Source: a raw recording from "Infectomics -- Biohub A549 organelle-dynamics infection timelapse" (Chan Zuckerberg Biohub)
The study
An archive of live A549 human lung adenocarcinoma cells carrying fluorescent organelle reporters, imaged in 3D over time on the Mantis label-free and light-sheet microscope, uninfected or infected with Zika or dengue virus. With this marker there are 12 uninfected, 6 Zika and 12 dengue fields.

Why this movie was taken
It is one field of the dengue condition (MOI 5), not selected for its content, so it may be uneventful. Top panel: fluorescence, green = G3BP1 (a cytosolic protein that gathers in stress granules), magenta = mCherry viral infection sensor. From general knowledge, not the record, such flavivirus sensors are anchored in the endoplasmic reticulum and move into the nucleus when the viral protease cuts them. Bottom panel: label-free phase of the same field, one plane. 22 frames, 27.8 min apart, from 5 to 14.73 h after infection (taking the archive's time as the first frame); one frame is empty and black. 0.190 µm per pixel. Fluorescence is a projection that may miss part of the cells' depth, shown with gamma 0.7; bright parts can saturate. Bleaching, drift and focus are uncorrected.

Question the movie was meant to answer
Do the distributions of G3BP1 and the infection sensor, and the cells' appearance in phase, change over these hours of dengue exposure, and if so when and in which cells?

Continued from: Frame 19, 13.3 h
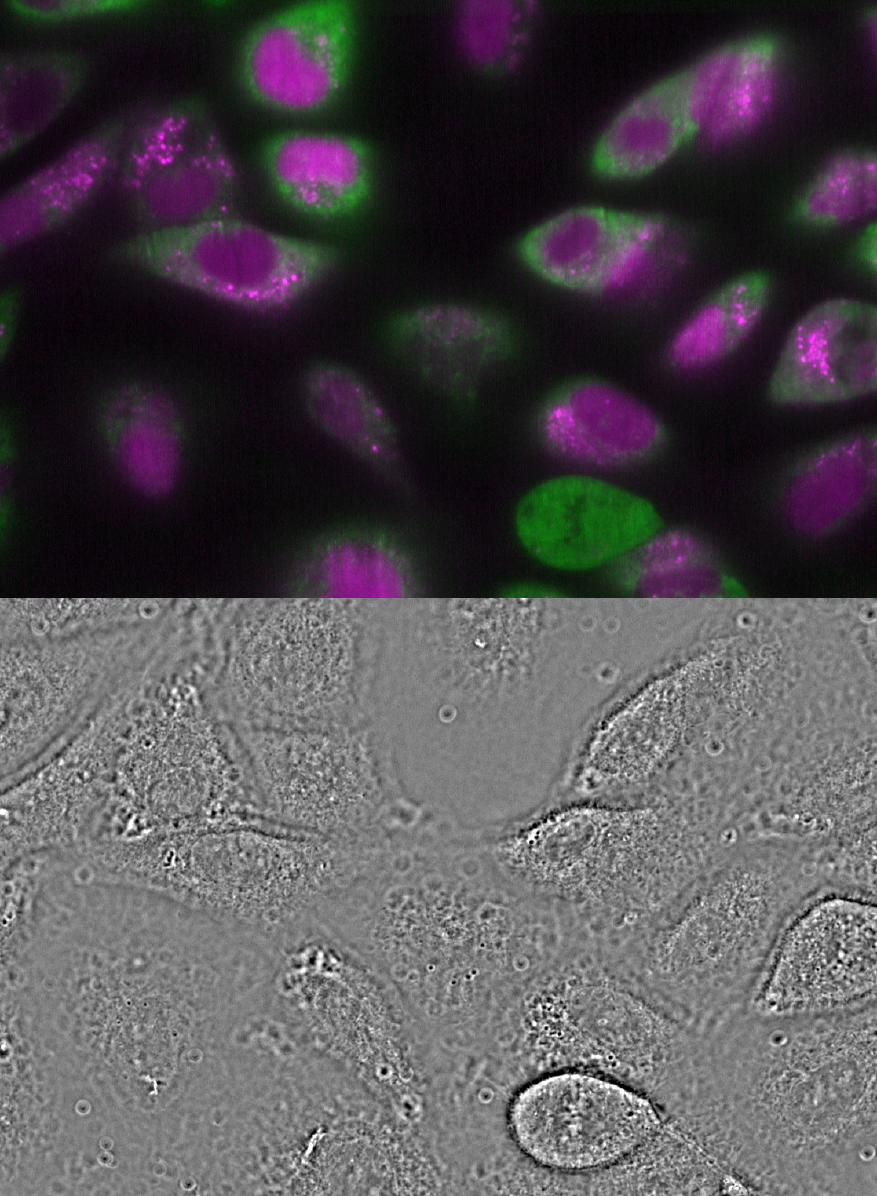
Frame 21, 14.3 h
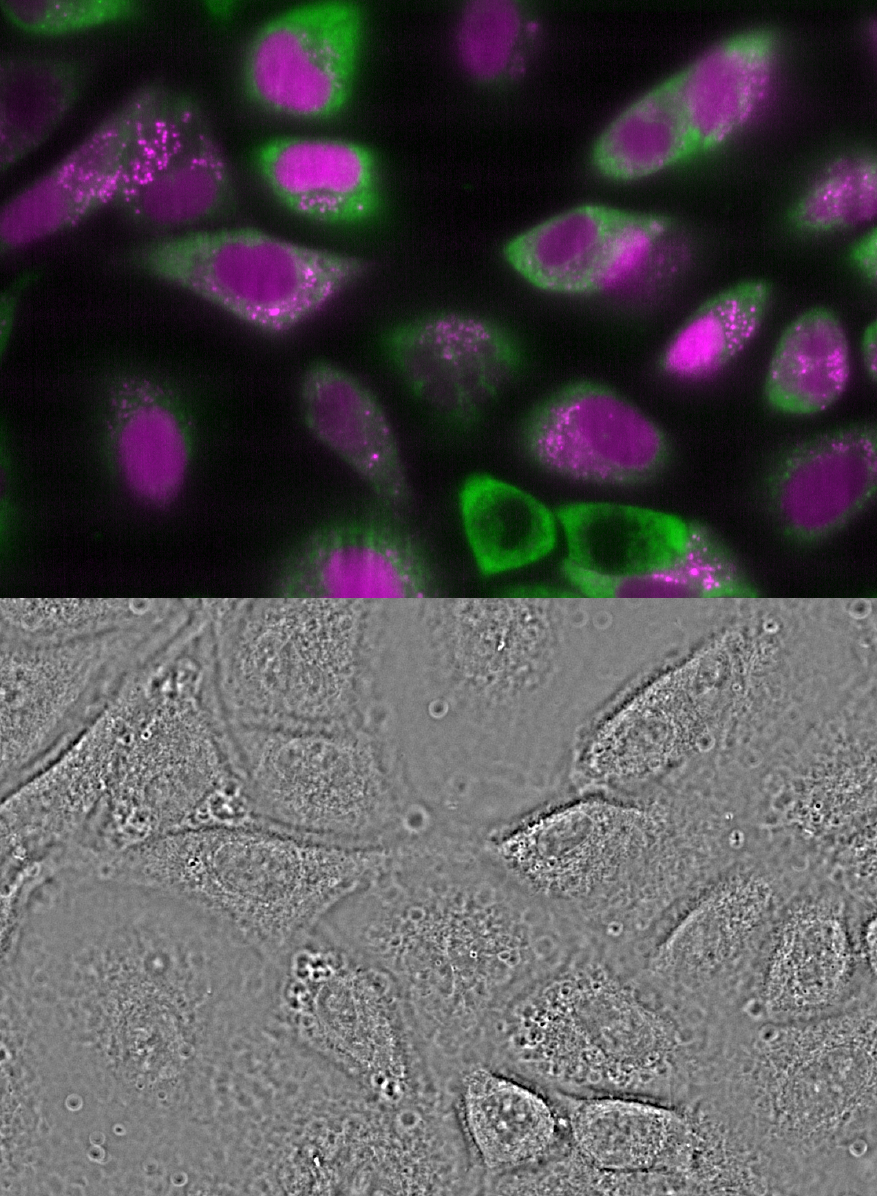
Both mitotic cells complete division, so cells in this dengue-exposed field still cycle past 14 h. The G3BP1-rich cell separates within one frame interval: at 13.8 h it is two rounded daughters, each with a bar of compact chromatin that excludes G3BP1. By 14.3 h they flatten, and the bars have become larger, rounded G3BP1-free zones, consistent with chromatin decondensing inside rebuilt nuclei. The side-edge cell, still uncertain at 13.3 h, is a constricted pair at 13.8 h, confirming mitosis. Its visible daughter respreads with sensor puncta still massed together.

G3BP1 changes in one cell for the first time. In a spread interphase cell beyond the new G3BP1-rich daughters, it gathers by 14.3 h into small, scattered cytoplasmic puncta that do not match the sensor puncta. These are probably small stress granules, formed if translation initiation is faltering. Sharper focus is a weaker explanation, since G3BP1 in other interphase cells does not turn more granular in the same frame.

The elongated cell's nuclear sensor roughly doubles from 13.3 to 14.3 h and separates clearly from its puncta, as viral cleavage would produce; sharper focus probably adds to this. Its sister's nucleus also brightens. The upper stacked nucleus levels off while the lower still climbs slowly, and the cell beneath the vesicle-laden cell and the dim, spread cell keep gaining.

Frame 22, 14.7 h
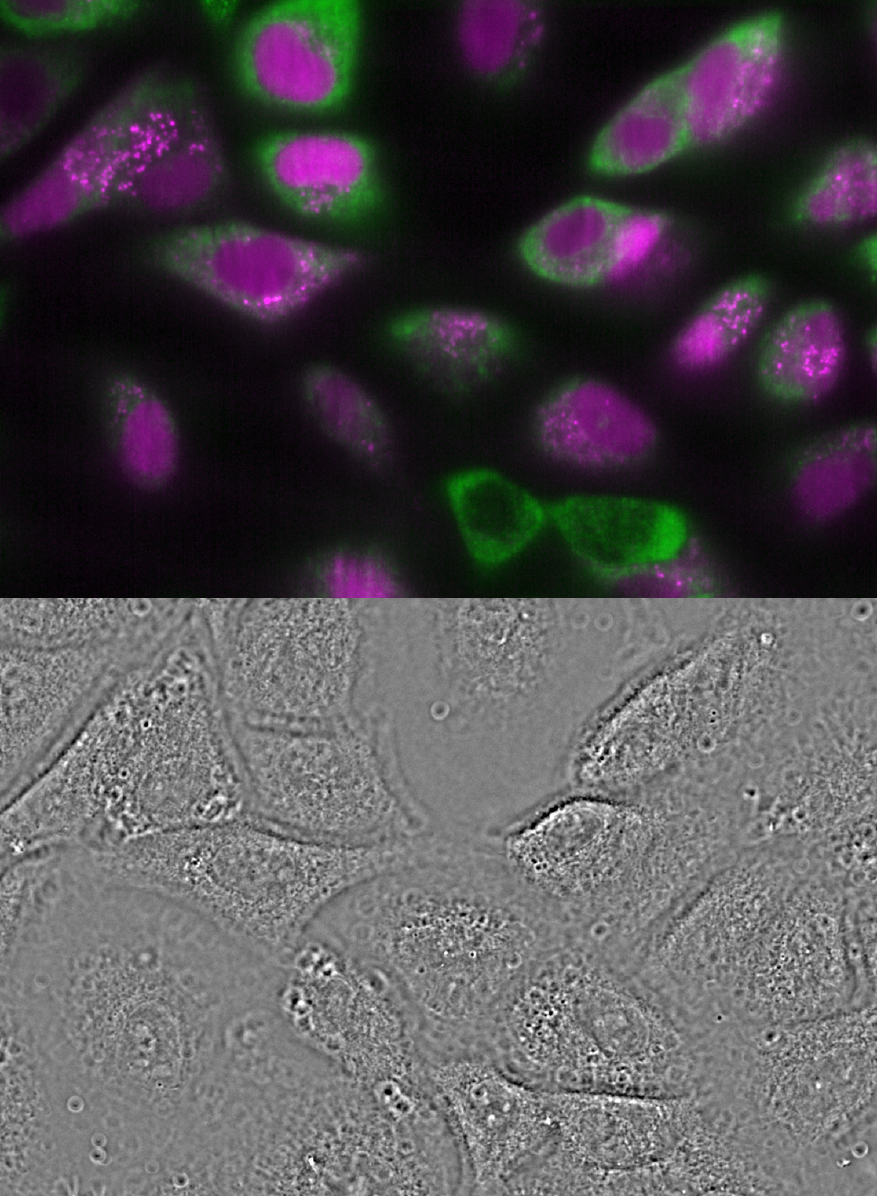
The two G3BP1-rich daughters move from division into interphase spreading. In phase, their bright, rounded edges give way to flat, textured bodies. Their G3BP1-free nuclear zones are broader, consistent with continued decondensation, though the right daughter's is hazier. They now taper toward each other and meet at a narrow point where a gap lay at 14.3 h. This may be a persisting midbody bridge, or simply renewed contact.

The infection evidence holds. The stacked nuclei stay bright, about four and eight times their sensor level at 5.5 h. The elongated cell's nucleus dims from its 14.3 h peak as it blurs, but remains well above its 13.3 h level. Its sister's nucleus, pressed against a G3BP1-rich neighbour, is now about as bright as the stacked pair. Nuclei in uninfected fields end at roughly 0.8 to 1.6 times their starting level, so viral cleavage is the most likely cause in these cells. Smaller gains elsewhere, as in the vesicle-laden cell, remain within that range.

The small G3BP1 puncta persist in the one spread cell where it is still in focus. No other cell forms clear granules, including those with the brightest nuclear sensor, as would be expected if virus suppresses them there. The central cell's compartments blur again, as focus would explain.

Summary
G3BP1 is a soluble RNA-binding protein that joins stress granules when translation initiation stalls. The sensor probably reports viral protease by releasing mCherry into the nucleus. From 5.5 to 14.7 h, most A549 cells kept G3BP1 diffuse in the cytosol, even during mitosis. One spread cell formed small G3BP1 puncta, probably stress granules, at 14.3 h and kept them at 14.7 h.

Nuclear sensor rose progressively. The stacked pair began to rise at about 7 to 8 h and ended about four and eight times brighter than at 5.5 h. Two sister cells born at 8.2 h followed from about 12 h, and the cell beneath the vesicle-laden cell and a dim, spread cell from about 12 to 13 h.

Cell division continued. Three cells divided between 6.9 and 8.2 h, a fourth at 8.7 to 9.2 h, and two more at 13.3 to 13.8 h. Dividing cells rounded, their nuclear compartment opened to cytosolic proteins, and chromatin excluded G3BP1. Daughters then rebuilt nuclei and spread. One edge cell contracted at 10.6 h and respread by 11.5 h, either retracting or dividing partly outside the field. No cell visibly lysed.

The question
The movie answers yes for the sensor. The stacked pair's nuclei change from roughly as bright as their cytoplasm (0.9 and 1.5 times it) at 5.5 h to about five to seven times brighter by 11.0 h, and keep rising. The change is gradual and is not matched by nuclear G3BP1, so focus or thickness does not explain it. In two uninfected fields of the same experiment, nuclear sensor ended at roughly 0.8 to 1.6 times its start, while another dengue field of this well showed rises like these. The timing matches a similar dengue reporter, which enters nuclei from about 8 h and does not in mock cells (PMC9640912). Viral cleavage is therefore the likely cause, though no viral protein was stained. Several cells gained too little to call. G3BP1 changes in one cell at 14.3 h; its other changes accompany mitosis. In phase, changes reflect division, retraction and spreading rather than evident cytopathic effect.

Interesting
1. Related or touching cells turn on together: the adjacent stacked pair first, then both sisters of the 8.2 h division. Sisters may inherit the same infection or reporter state. Confidence in the rises is high, in shared inheritance low. Lineage tracking with NS3 or E staining would test this.

2. Sensor puncta pass through mitosis and, at 8.7 to 9.6 h, disperse then gather beside daughter nuclei. Uninfected cells carry them too, so they are not an infection sign. They may be endolysosomes holding mCherry, which resists degradation. I am confident of inheritance, moderately so of identity. LysoTracker or LAMP1 co-imaging and nocodazole would test identity and microtubule transport.

3. The G3BP1 puncta arise in a cell with only a modest nuclear sensor gain, while the brightest nuclei sit in cells without clear granules. In another field of this well, one cell formed similar puncta at 12.9 h and lost them within about an hour and a half. Granules may form briefly before virus suppresses them; other work finds them absent from dengue-infected cells (PMC6613768). Confidence is moderate that they are granules and low for the order. Minute-scale imaging with a second granule marker such as TIA-1 would test it.

